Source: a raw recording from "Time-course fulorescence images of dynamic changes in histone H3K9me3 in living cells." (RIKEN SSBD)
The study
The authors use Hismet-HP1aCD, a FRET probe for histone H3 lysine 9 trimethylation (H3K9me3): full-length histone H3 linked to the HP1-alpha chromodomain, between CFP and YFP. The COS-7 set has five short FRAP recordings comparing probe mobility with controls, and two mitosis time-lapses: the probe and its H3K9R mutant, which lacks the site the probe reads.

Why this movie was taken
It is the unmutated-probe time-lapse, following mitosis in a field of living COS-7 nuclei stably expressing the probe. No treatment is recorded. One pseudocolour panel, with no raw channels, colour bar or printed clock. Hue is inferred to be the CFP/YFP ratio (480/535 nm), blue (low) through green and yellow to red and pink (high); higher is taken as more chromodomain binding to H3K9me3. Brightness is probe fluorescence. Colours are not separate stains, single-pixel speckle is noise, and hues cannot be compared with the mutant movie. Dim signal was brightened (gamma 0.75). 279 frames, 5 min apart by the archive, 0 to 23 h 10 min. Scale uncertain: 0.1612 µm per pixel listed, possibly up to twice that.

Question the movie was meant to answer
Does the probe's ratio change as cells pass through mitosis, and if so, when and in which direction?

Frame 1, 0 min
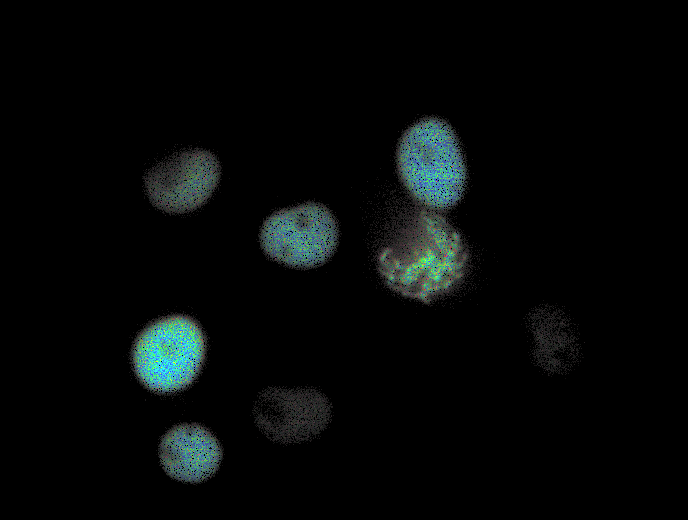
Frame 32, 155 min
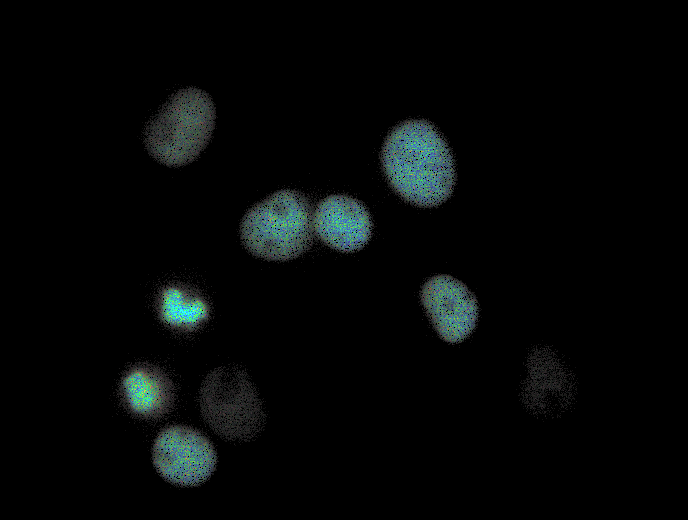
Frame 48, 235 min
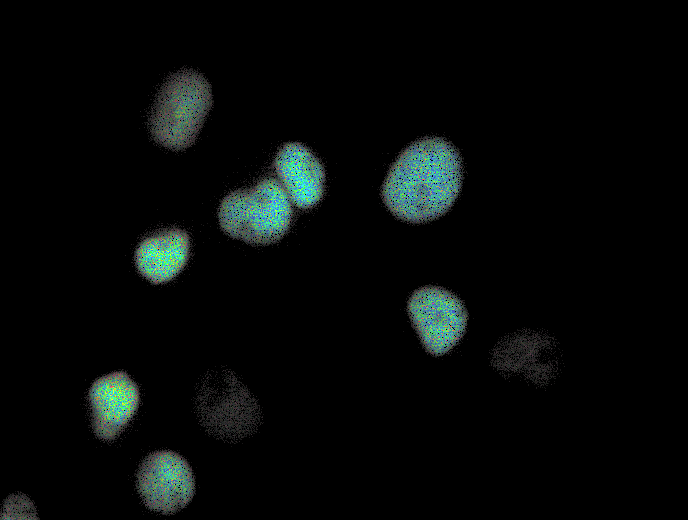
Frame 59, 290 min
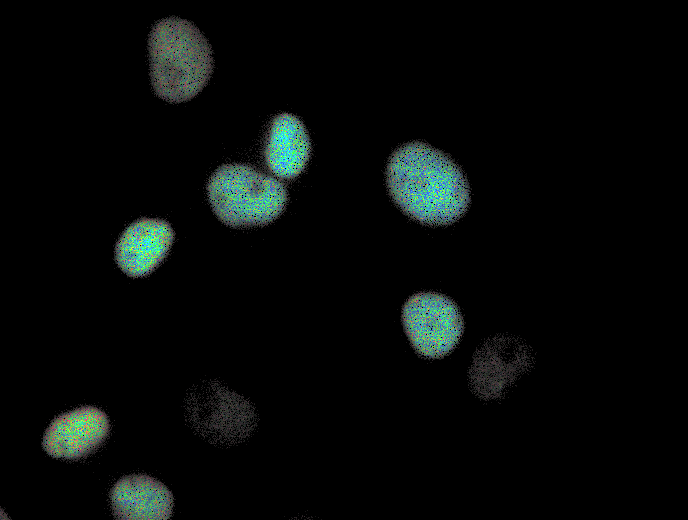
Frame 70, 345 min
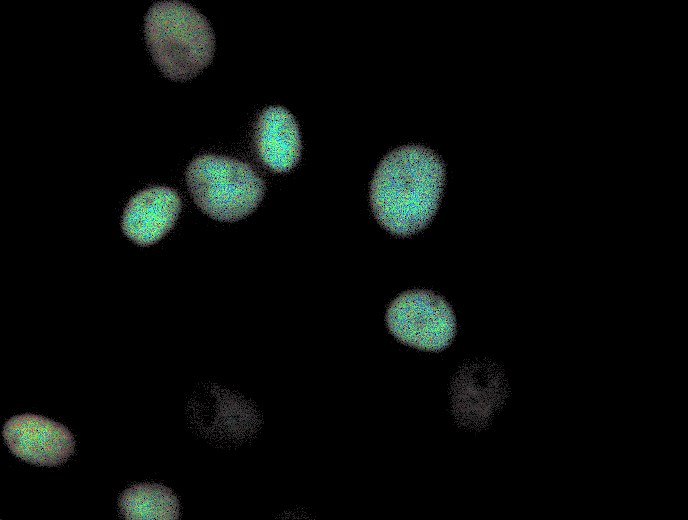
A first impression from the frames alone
The ratio rises and falls too fast to be an easy fit to making and erasing H3K9me3. Seen: the ratio climbs within one to a few frames in a still-smooth nucleus (75-90 min and 765-775 min) and is back near its earlier level about 10 min after sisters part. Known: in other systems bulk H3K9 trimethylation usually changes over hours, largely through new histone deposition and slow methylation. Inference: the probe may be seeing access to an existing mark rather than new methylation. One possibility is that endogenous HP1 is ejected in late G2, so the tethered chromodomain briefly occupies vacated H3K9me3 before serine 10 phosphorylation weakens its own grip. The opposite K9R behaviour in the companion movie fits any lysine 9-dependent step, including this one.

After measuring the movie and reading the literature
H3K9me3 sensor switches abruptly before nuclear envelope breakdown
In both of the two cells that could be followed into division, a sensor meant to read a silencing mark on histone H3 switched colour across the whole nucleus within about 10 minutes, before the nuclear envelope broke down. It moved most of the way back within about 10 minutes of the chromosomes separating, but the cause of the switch is untested.

What cannot be tested comes first. There are no raw channels, colour calibration, HP1 or S10ph signal or inhibitor, and only one mutant mitosis. Mechanism and even ratio polarity are therefore unverified.

The surge is real. In 2 of 2 cells followed into division the hue index jumps within about 10 min, 15-20 min before chromosomes resolve: 0.29 to 0.76 in the bright nucleus and 0.50 to 0.77 in the isolated one. Ordinary steps have an SD of 0.027, and the only steps above 0.1 among 1,264 belong to these cells. Neighbours are flat. In 3 of 3 scorable divisions the index falls within 5-10 min of sister separation, though daughters of both cells with a baseline stay slightly above it. A fourth, dim division cannot be scored.

The data are a pseudocolour excerpt. Clipping and pixel averaging distort step size, but mean, median and fraction above mid-scale agree, so they did not create the steps. If the images are projections or single planes is not recorded; uniformity in depth is unknown.

In the bright cell the mid-rise frame is even from rim to centre and between dense and sparse chromatin; synthetic rim-only or dense-only steps would have been detected. This suits a nucleus-wide trigger better than spreading methylation, but it is one cell at 5-min sampling.

The K9R cell shows no rise. It falls around envelope breakdown and recovers from metaphase onward. A lysine 9-independent mitotic decrease is therefore plausible, overlaid in the normal probe by a lysine 9-dependent increase. Normal metaphases stay above baseline (2 of 2) and above daughters (3 of 3); K9R metaphase is below both.

The reader's general inference, a change in reading rather than writing, is favoured at about 65%. The specific story is less so. Part of the gain is lost at envelope breakdown in both cells, which fits it, but K9R falls around then too. The remaining signal coexists with the stage at which S10 is reported mostly phosphorylated. That comparison crosses cell types and assumes additivity, so it weakens the story without excluding it. If polarity is opposite to that inferred, S10ph-driven release explains the pattern more simply. Real H3K9me3 accumulation remains possible; published stains disagree.

The nearest paper opened, PMC13675386, covers S10ph beside K9me3 in populations. What is left as new is single-cell timing and the two-component pattern, and the unseen source paper may already plot the timing. Polarity calibration and an S10A probe would decide most.

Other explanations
1. True rapid trimethylation and loss (20%). For: needs lysine 9; PMC13159125 describes early-mitotic SUV39H1-dependent H3K9me3 accumulation. Against: speed, uniformity in A, reversal in 5-10 min. Not excluded; reaction rates were not measured.

2. The reader's sequence: endogenous HP1 ejected, tethered chromodomain occupies the vacated mark, S10ph then weakens it (10%, within b). For: part of the gain is lost at NEBD in 2 of 2 cells, as S10ph weakening would predict. Against: K9R also falls around NEBD, so that loss need not be lysine 9-dependent; signal remains above baseline in metaphase in 2 of 2; S10ph is reported on 86-91% of H3K9me0-me3 peptides at 30 min of free-running mitosis. No HP1 channel.

3. pH, ions, crowding or fluorophore refolding (5% for the rise). Against: K9R has no rise. Plausible for the fall shared with K9R.

4. Imaging or display artefact (5%). Against: flat neighbours, dim cell E repeats, clip-insensitive statistics agree. The mutant movie has its own unknown display range.

5. Other, including direct S10ph charge effect on the linker or a K9R-specific conformational defect (5%).

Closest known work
Nearest opened: PMC13675386 (opened). S10 is phosphorylated on 86-91% of H3K9me0-me3 peptides at 30 min of free-running mitosis; it restates the methyl-phos switch (S10ph displaces HP1 from H3K9me3; Fischle 2005, Hirota 2005, cited there, not opened). Same: mitotic control of HP1 engagement with K9me3. Differs: population mass spectrometry, no live reader. Left as new: minute-scale single-cell timing of entry and exit for this probe, uniformity in one cell, and the opposed K9R component.

PMC13159125 (opened): early-mitotic H3K9me3 accumulation through SUV39H1 by blots and stains; same direction as the assumed polarity, no live kinetics.
PMC9224986 (opened): H3K9me3 staining barely detectable in early mitosis, back in telophase; opposite direction, epitope masking possible.
PMC10602519 (opened): H3K9me3 co-stains with S10ph at each mitotic stage.
PMC10113154 (opened): HP1 proteins and SUV39H enzymes found on mitotic chromosomes.
PMC4522274 (opened): FRET sensors report enzyme balance and do not quantify endogenous marks.
PMC6629662 (opened): H3K9 acetylation FRET probe; no comparable mitotic result in passages read.
Not opened, from memory: a 2018 H3K9me3/H3S10p dual FRET study (Peng and colleagues) reporting anticorrelation at mitosis, and a 2022 paper likely to be the source. Both are leads only, and either could reduce novelty.

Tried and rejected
Saturation: dim cell E repeats. Brightness-dependent hue: r=-0.06. Field-wide jump: neighbours flat. Slow hue drift 0.26 to 0.62 over 23 h: much slower than the steps. Hue clipping: mean, median and fraction above 0.5 agree. Spread from rim or dense chromatin: not seen at mid-rise in A, and synthetic versions are detected. Cytoplasmic haze: a chromosome-only mask keeps the curve shape. Dim fourth division: measured, unscorable. First tracking of A failed and was redone. Cyclin B and HP1 timing searches hit the limit; Park 2011 not open; a guessed id was an unrelated paper.

